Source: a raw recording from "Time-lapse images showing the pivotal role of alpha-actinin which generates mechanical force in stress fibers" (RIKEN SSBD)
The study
The authors reduce all four isoforms of the actin crosslinker alpha-actinin in mouse C2C12 myoblasts with an shRNA and compare them with cells expressing a non-targeting shRNA. The collection holds confocal time-lapses of myosin IIA and actin in stress fibers, FRAP of GFP-actin, and 4-hour phase-contrast migration movies on glass or soft gel.

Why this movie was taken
It is one of several control recordings for the single-cell migration assay, to be compared with knockdown cells and with the other substrate. Live cells expressing the non-targeting shRNA were seeded sparsely on a fibronectin-coated 2.3 kPa polyacrylamide gel and grown overnight. Single panel; grey is phase contrast, with no fluorescence (Nikon BioStation IM, 37 C, 5% CO2). 25 frames, 10 min apart, 0 to 240 min; 0.441 µm per pixel, field 353 x 265 µm. No stimulus or drug is recorded. Of 7 focal planes 2 µm apart, the sharpest overall is shown throughout. Contrast is fixed, so bright halos can clip; drift and background are uncorrected. Whole-field brightness changes are probably instrumental, and stationary blurred rings probably optical or out-of-focus material (both inferred).

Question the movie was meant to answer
How do control myoblasts on a soft substrate move and change shape, if at all, over 4 hours?

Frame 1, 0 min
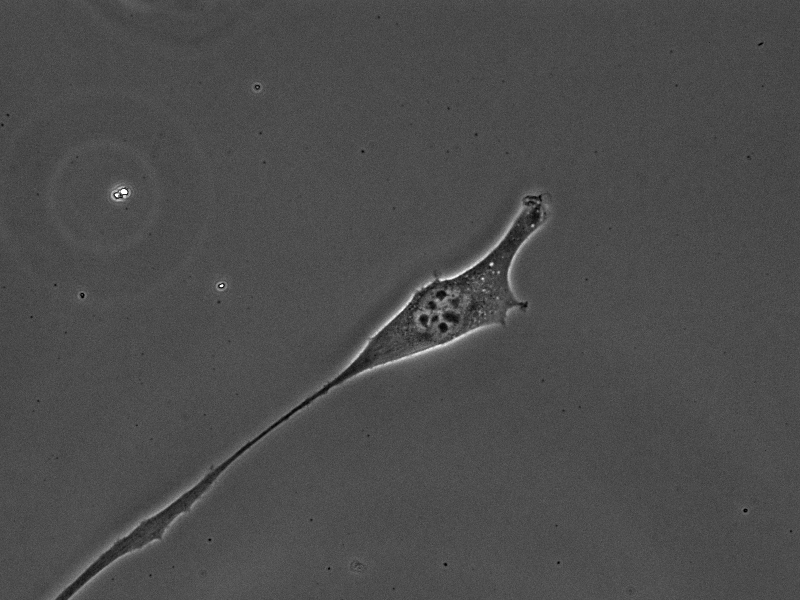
A single C2C12 myoblast is stretched along one axis, held between a broad body and a very long tail. It grips fibronectin through integrin adhesions, which link to actin bundles crosslinked by alpha-actinin and pulled by myosin II. In crawling cells generally, actin polymerization pushes the front out, new adhesions hold it, and myosin contraction brings the body forward and peels off the rear. A 2.3 kPa gel yields to this pull, and in many cell types soft substrates limit adhesion growth and spreading. Here alpha-actinin should be at normal levels, so the cell sets the baseline for the knockdown.

The body, with one large nucleus holding several dark nucleoli, tapers into a thin process that runs more than 150 µm and leaves the field, widening partway into a spiky-edged, probably adherent stretch. At the opposite end, a narrow arm ends in a dark, folded tip with a faint thin fringe, probably a ruffle. The smooth concave edge between this arm and a small neighbouring spike suggests cortical tension between two anchored points. Phase-bright vesicles lie between nucleus and arm. The cell is therefore polarized in shape, and the arm is probably its front, but one frame cannot show whether it is advancing or whether the tail is retracting.

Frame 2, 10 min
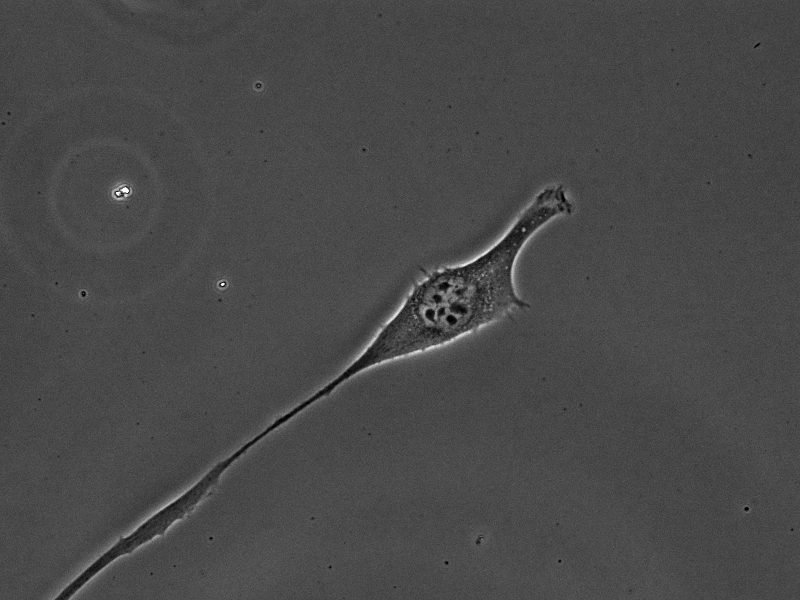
The myoblast is advancing on the arm side, which confirms the arm as its front. The tip has moved roughly 10 µm and turned slightly away from the long axis, while the nucleus has followed by only about 3 to 4 µm, so the cell is lengthening at this end. The folded tip has been rebuilt into a blunt end with several dark ridges, probably ruffles of newly polymerized actin testing the gel for adhesion.

The neighbouring spike keeps its place as the body draws up to it, which fits an anchored adhesion. The small notch below has filled in, leaving fine projections, and the concave edge toward the arm stays smooth, as expected if cortical tension persists. Other fine projections have lengthened beside the nucleus; they could be filopodia or retraction fibres.

The tail still runs out of the field, so its rear end has not visibly released. Its widened stretch now bulges closer to the body, suggesting cytoplasm moving forward or local re-spreading rather than wholesale retraction.

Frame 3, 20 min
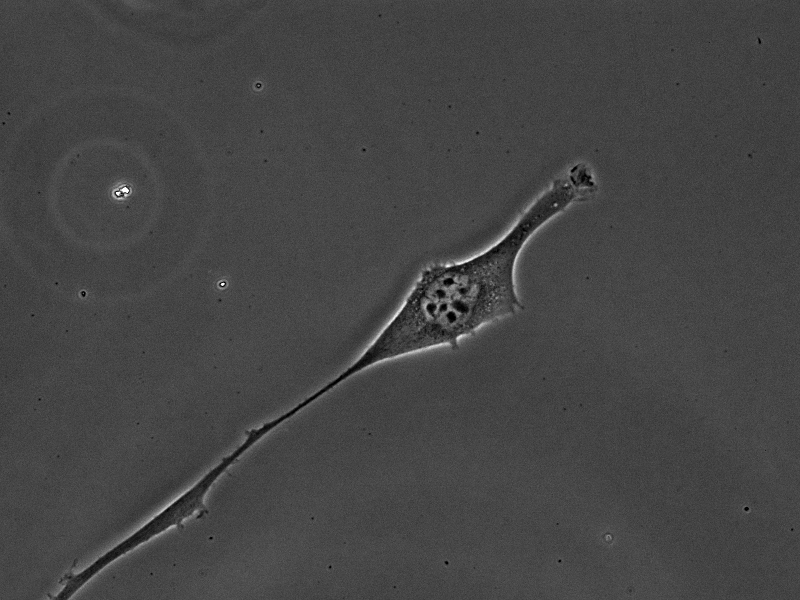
The myoblast is now lengthening mainly by extending its front. The tip has advanced about 15 µm, faster than in the last interval, while the nucleus has moved only 1 to 2 µm, so traction at the front is not yet bringing the body along. The tip has become a compact head full of dark folds, with a faint fringe beside it. Probably actin-driven ruffles are lifting or folding back because their adhesions to the gel are still weak. Cytoplasm follows: granules line the arm, and a bright vesicle, if it is the same one, has kept pace with the tip.

The spike has shortened slightly but still anchors the concave edge. A small new projection has formed beneath the nucleus.

The tail has not visibly released. It has sprouted small projections at several points, and its widened stretch now has a spiky side corner, favouring local re-spreading over a forward flow of cytoplasm. Protrusion is therefore not confined to the front.

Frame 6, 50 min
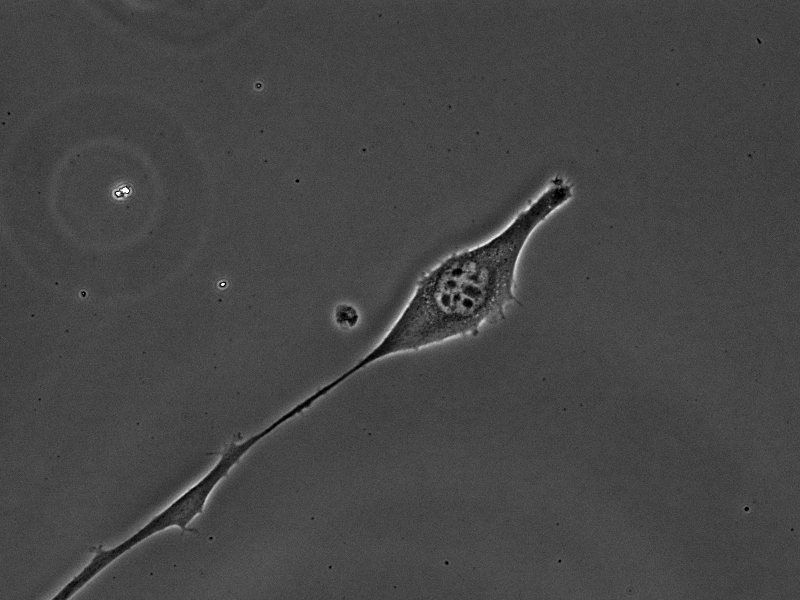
The myoblast has switched from extending its front to shortening it, and the body is catching up. The tip reached slightly farther by 30 min, then pulled back over two frames to finish about 10 µm behind its 20-min position. Meanwhile the nucleus moved forward 8 to 9 µm, fairly steadily. This pattern suggests myosin contraction pulling on weak tip adhesions that slipped or let go, while firmer grip elsewhere supported the body's advance. Dark folds behind the tip at 40 min, then a thicker, darker arm, suggest its contents are being compacted. This supports the earlier guess of weak adhesion under the ruffles.

The spike has barely moved, so it remains the best candidate anchor as the body draws toward it.

The tail still leaves the field. A small bump on its far part shifted steadily toward the body by roughly 15 µm, while the widened stretch put out spikes on both sides. Local remodelling or partial rear slippage could explain this. The round particle drifted in from outside, so the cell probably did not shed it.

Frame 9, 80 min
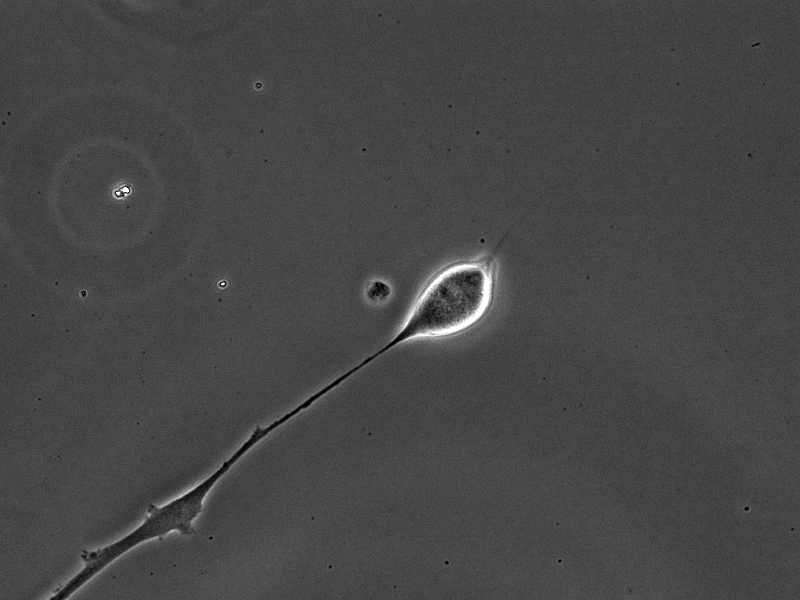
The myoblast has stopped crawling and is rounding up, probably to enter mitosis. Its nucleus changed first. The nucleoli were still crisp at 60 min, but by 70 min, with the cell still spread, they had broken into a mottled texture and the nuclear border had faded, as in prophase. By 80 min the arm had pulled in by about 40 µm and the body had become a compact, taller teardrop with a bright phase halo.

In other animal cells, Cdk1 drives adhesion disassembly while RhoA-driven cortical myosin and osmotic pressure round the cell. A fine strand along the arm's former path is probably a retraction fibre still attached to the gel. The spike is gone, so that anchor was released too.

The tail did not retract, and its widened stretch re-spread, so rounding is confined to the body. Chromosomes are not resolved, so contractile collapse or early death remains possible. The front's earlier shortening, which I blamed on slipping adhesions, may partly have been pre-mitotic de-adhesion.

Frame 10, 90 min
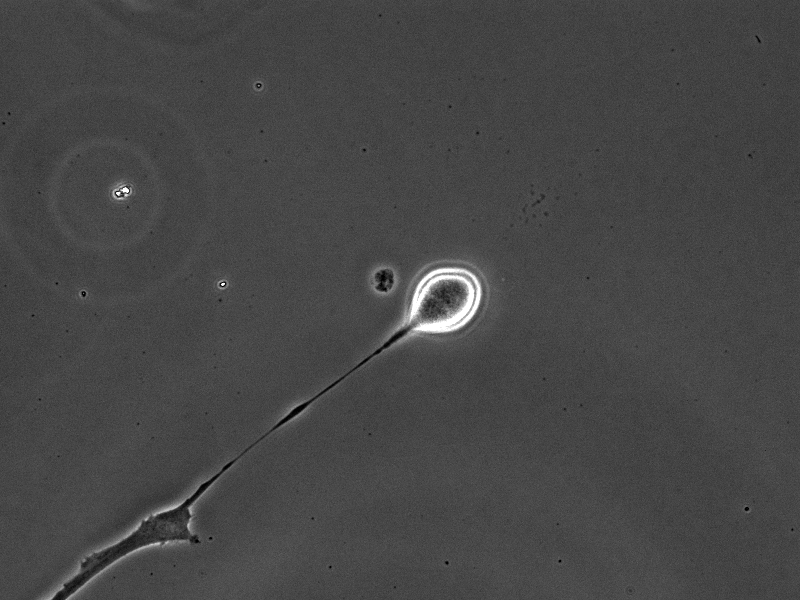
The myoblast is completing its rounding. Its body has drawn in from about 50 to 40 µm long and become a brighter, taller drop, consistent with cortical tension and pressure as it lets go of the gel. The former front has detached completely: its strand is gone, leaving dark specks around the old tip site, probably torn adhesion or membrane remnants. This fits mitotic entry, but no chromosome plate or furrow is resolved, so contractile collapse is not excluded.

The tail still tethers the body but has straightened and thinned between spindle-shaped swellings, and its small spike has disappeared. It is probably under tension, with cytoplasm gathering into beads as local adhesion and cytoskeletal support are lost. Beyond this thread, the widened stretch has spread into a broad end with a concave edge between two corners, so protrusion and adhesion continue there. It may be an independently active tail domain or, with its far end out of view, part of a second cell; I may have been wrong to assume one cell.

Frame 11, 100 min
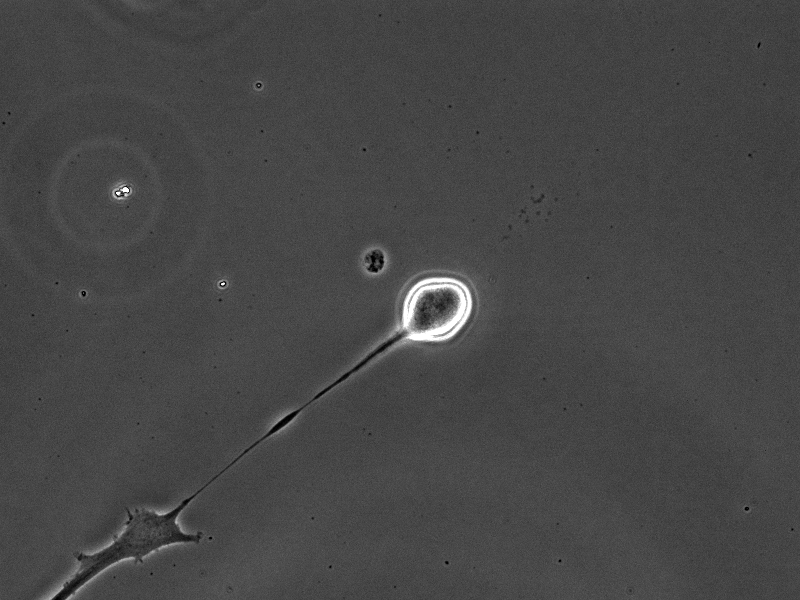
The rounded myoblast is now being pulled backward along its own tail instead of crawling. With the front adhesions gone, little opposes the tether's tension. The body has moved about 5 µm toward the widened end, and the thread's main swelling has moved a similar distance the same way, while marks on the gel stayed put. Their spacing barely changed, so most of the shortening lies in the stretch beyond the swelling. Elastic recoil or actomyosin contraction could drive this. The small swellings nearest the widened end have largely gone, so their cytoplasm has probably drained into it.

The body is slightly shorter and less pointed, as if rounding is nearly finished. Its mottled interior shows no resolved chromosome plate or furrow, so mitosis stays likely but unproven.

The widened end has broadened and put out spikes on both sides, so it still protrudes and probably anchors the tether. No nucleus is clear there, so whether it belongs to a second cell is unresolved.

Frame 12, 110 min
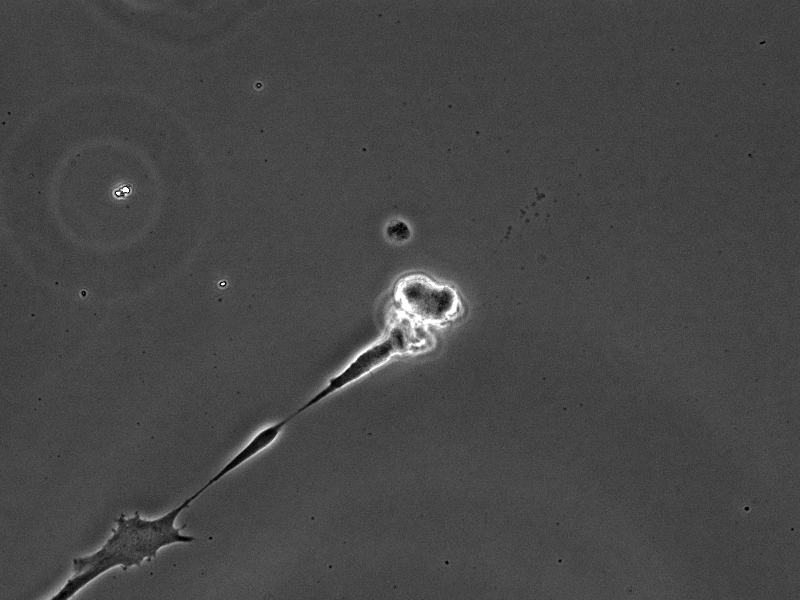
The myoblast is probably leaving metaphase and starting to divide, about 40 min after its nucleoli dispersed. The rounded body has become two-lobed, with a notch on one side and two dark masses about 13 µm apart, as expected if separating chromosome sets lie on either side of a young furrow. A third dark bar, roughly 4 by 9 µm, lies across the tail base about 20 µm from the nearer mass. It could be another chromosome set, so the division need not be bipolar, or only cytoplasm framed by bright bleb halos. The notch is one-sided and chromosomes are not resolved, so none of this is proof.

Meanwhile, bleb-like bulges have erupted at the tail base, and the adjoining tail has thickened from about 3 to 10 µm over some 30 µm. In other dividing cells, cortical contraction raises pressure, and cytoplasm escapes where the cortex is weak; the tail may be acting as such an outlet. Its main swelling has enlarged and moved about 11 µm away from the body, so the shift I attributed to recoil at 100 min may partly have been cytoplasmic flow.

Dying cells also bleb, but the paired masses favour division. The widened end stays attached and bristles with more fine spikes.

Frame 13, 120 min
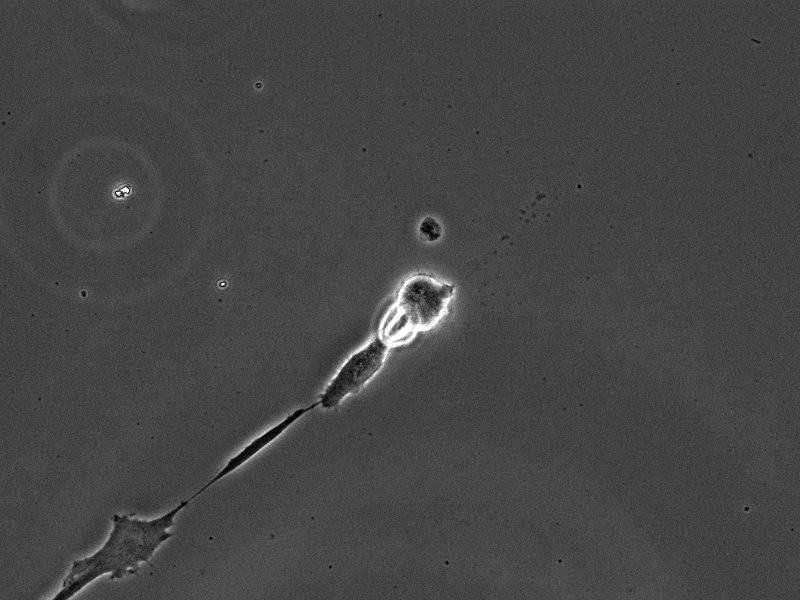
The myoblast is leaving its rounded state and gripping the gel again, as expected after mitosis and hard to reconcile with death. The body has stayed in place but lost its two-lobed outline and much of its halo, flattening into a ruffled domain about 25 µm across with a small pointed tip facing the former front. In other cells, falling Cdk1 activity lets adhesions and Rac-driven protrusion return.

The thickened tail has also flattened, to about 15 µm wide and 40 µm long, with fine spikes, and its far end has moved roughly 10 µm farther from the body. It is now an actively spreading domain rather than just the pressure outlet I proposed. A bright, folded lobe, still tall, separates the two domains.

Either this lobe or the tail domain could be the second daughter. No paired nuclei are clear, and the 110-min notch is gone, so completed cytokinesis is unproven. The distal swelling has stretched toward this domain, leaving only a short, thin link.

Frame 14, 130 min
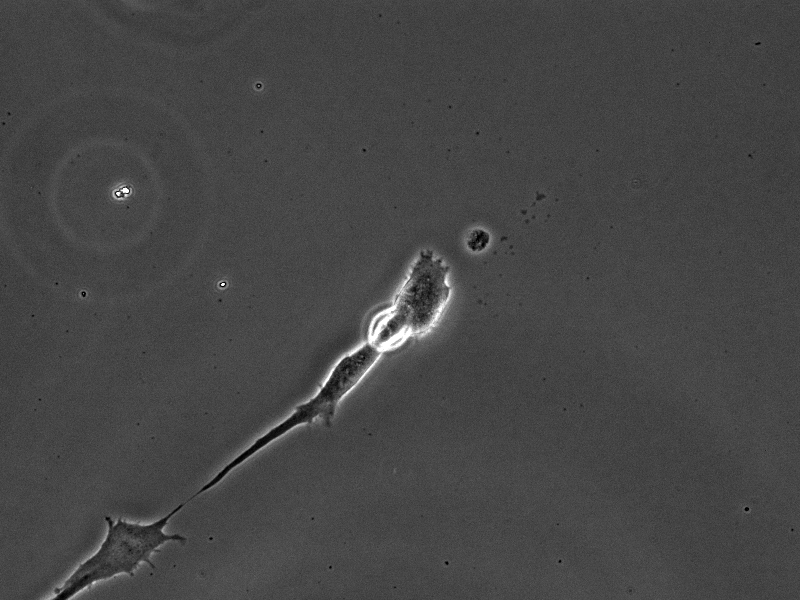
The myoblast's two ends are respreading in opposite directions, as expected of daughters re-adhering after mitosis. The body domain has lost most of its halo and flattened into an oval about 37 µm long. Its leading edge has advanced roughly 10 µm, led by a fringe of short projections beside the former front axis. The pointed tip has gone, so it is probably building a new front rather than reusing the old one.

The tail domain has narrowed slightly and put out a small ruffled fan. Its thin link to the distal swelling has filled, leaving a continuous taper, so cytoplasm has probably moved along the tail. The tether to the widened end remains, though very thin.

The folded lobe between them has become rounder and shifted about 5 µm tailward. It could be a tall, still-rounded daughter, or the daughters' unspread rears pressed together. Dark spots in the tail domain might be re-forming nucleoli, but no nuclear border is clear, so completed cytokinesis stays unproven.

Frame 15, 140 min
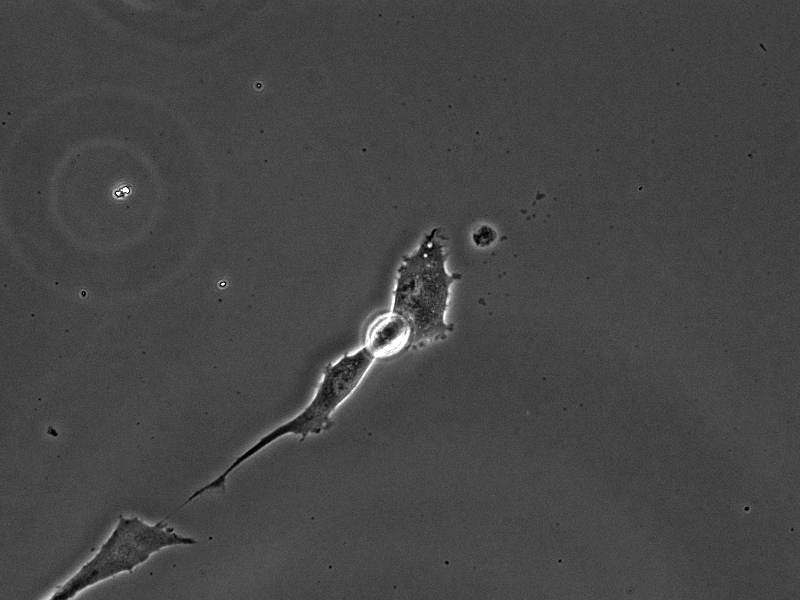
The myoblast's two respreading ends keep gripping the gel, and the body domain is clearly repolarizing. Its leading edge has advanced another 10 µm or so, stretching it to about 50 µm with a dark, ruffled tip and two phase-bright vesicles just behind, possibly macropinosomes. Smooth concave edges now span short, dark projections along its flank, as expected if contractile cortex pulls between new adhesions.

Nuclei are probably beginning to re-form. The tail domain now shows a faint oval outline with dark spots, and the body domain a pale patch holding dark bars, as expected when nucleoli reassemble in a new nucleus. The lobe between the domains has stayed in place and lost most of its folds, becoming a smooth, bright dome about 20 µm across. This favours one tall, rounded compartment over the pressed-together rears I suggested. It could be a late-spreading daughter or bulging cytoplasm; its halo hides any nucleus, and cytokinesis remains unproven.

The tail domain remains spread, and its process has put out a small triangular foot farther along. Beyond that, the tether thins to a barely visible strand. The widened end has pulled its tethered corner back, leaving fine, probably retraction, fibres, while an adjacent corner extends. It behaves increasingly like a separate cell, though complete separation is not resolved.

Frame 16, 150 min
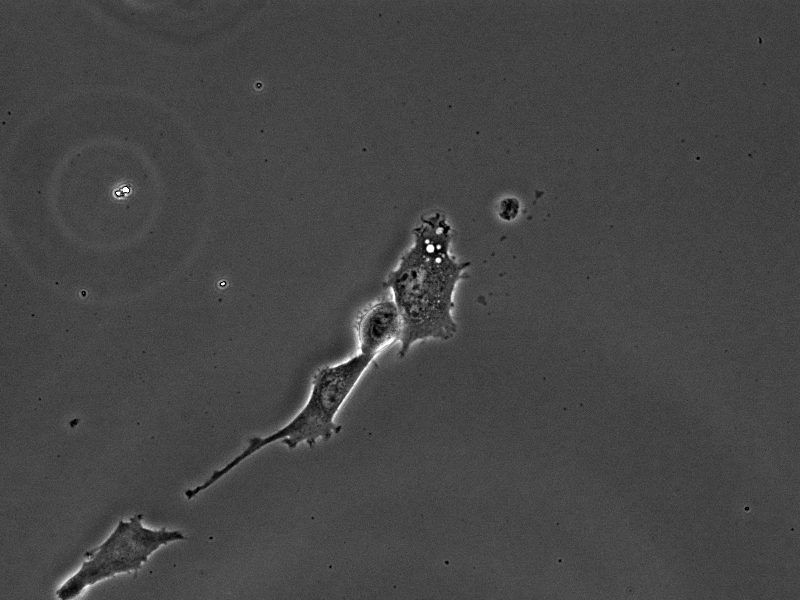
The myoblast's respreading ends are rebuilding interphase nuclei, the best evidence yet that it has divided. The body domain now shows crisp dark nucleoli, and the tail domain's oval nuclear outline with dark spots is plainer, so these two domains are the likeliest daughters. Neither nuclear border is complete, and no cut between the daughters is resolved.

The dome between them has lost most of its halo and flattened, putting out a thin fringe with fine radial fibres. It is now adhering too, and its folded, dark interior leaves open cytoplasm or a third nucleated compartment, as an abnormal division could produce.

The body domain's ruffled tip has advanced about 7 µm. Behind it, two bright vesicles have become about six, the largest roughly 4 µm wide, strengthening the macropinosome interpretation.

The tether to the widened end has probably snapped. The strand is no longer visible across a gap of about 17 µm, and the tail process now ends in a dark bulb close to where its thick part met the strand 10 min ago. Recoil of a broken tether would leave such a bulb, though a thread too thin for phase contrast could survive. Whether the widened end has its own nucleus remains unclear.

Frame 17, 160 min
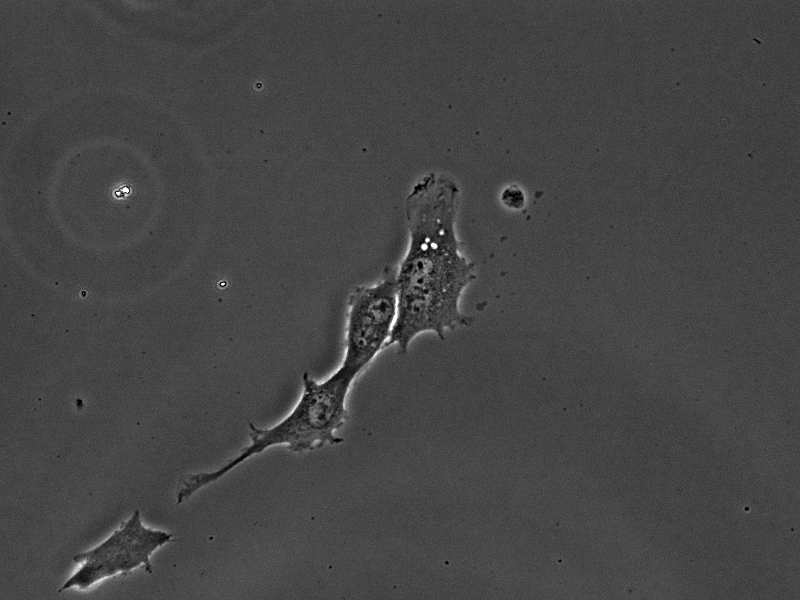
The myoblast has probably divided abnormally, into three nucleated compartments. The former dome has flattened into an elongated domain with nucleus-like outlines and dark nucleoli, while the body and tail domains also show clearer nuclei. My earlier view of the dome as bulging cytoplasm or pressed-together rears now looks wrong. Multipolar chromosome segregation could produce this. Nuclear material in the body and middle domains looks lobed or divided, so each may hold a misshapen nucleus or several.

A bright cleft largely separates the body from the middle domain, but a thick neck still joins middle to tail, so cytokinesis there appears incomplete.

The body domain has thrown out a thin lamella about 20 µm wide, advancing its tip roughly 17 µm. The vesicles stayed behind and the largest shrank or broke up, as maturing macropinosomes can. The tail's nucleus moved about 11 µm outward, so the ends keep separating.

The widened end is now wholly in view without a clear nucleus, and may be a motile cytoplasmic fragment.

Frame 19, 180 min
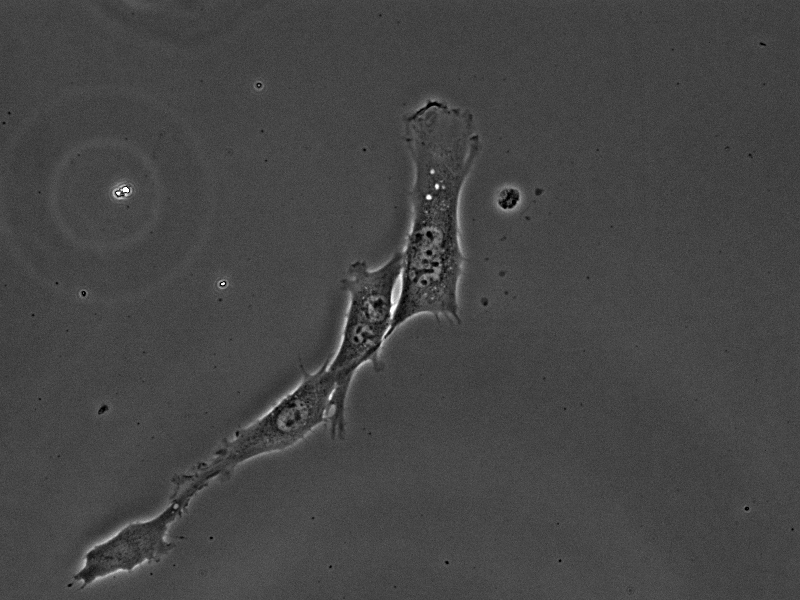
The body cell has moved from repolarizing to true crawling. Its broad lamella advanced about 20 µm, then 12 µm, while its nuclear material followed by about 12 µm and its rear edge drew in by about 9 µm. The flank spikes smoothed out, leaving only short fibres at the rear, as expected if actin-driven protrusion leads and myosin contraction pulls old adhesions free.

The middle domain now shows two separate, nucleolus-containing nuclei, while the body's nuclear material remains long and lobed and the tail has one oval nucleus. This strengthens the case for abnormal chromosome segregation, probably multipolar.

The middle domain has put out a fingered process beside the tail domain, with bright gaps between them. My thick neck may therefore now be overlapping cells. A straight dark strand also runs from the body cell's rear corner across the middle domain toward the tail cell; it could be a lingering intercellular bridge, an overlapping process or an actin bundle, so abscission is not resolved.

The tail's nucleus moved another 12 µm outward. Its process forked at 170 min, and one swollen branch sent a thin thread to the apparently anucleate widened end. By 180 min that thread had become a short neck, as if the two ends had found each other again; whether they have fused is unclear.

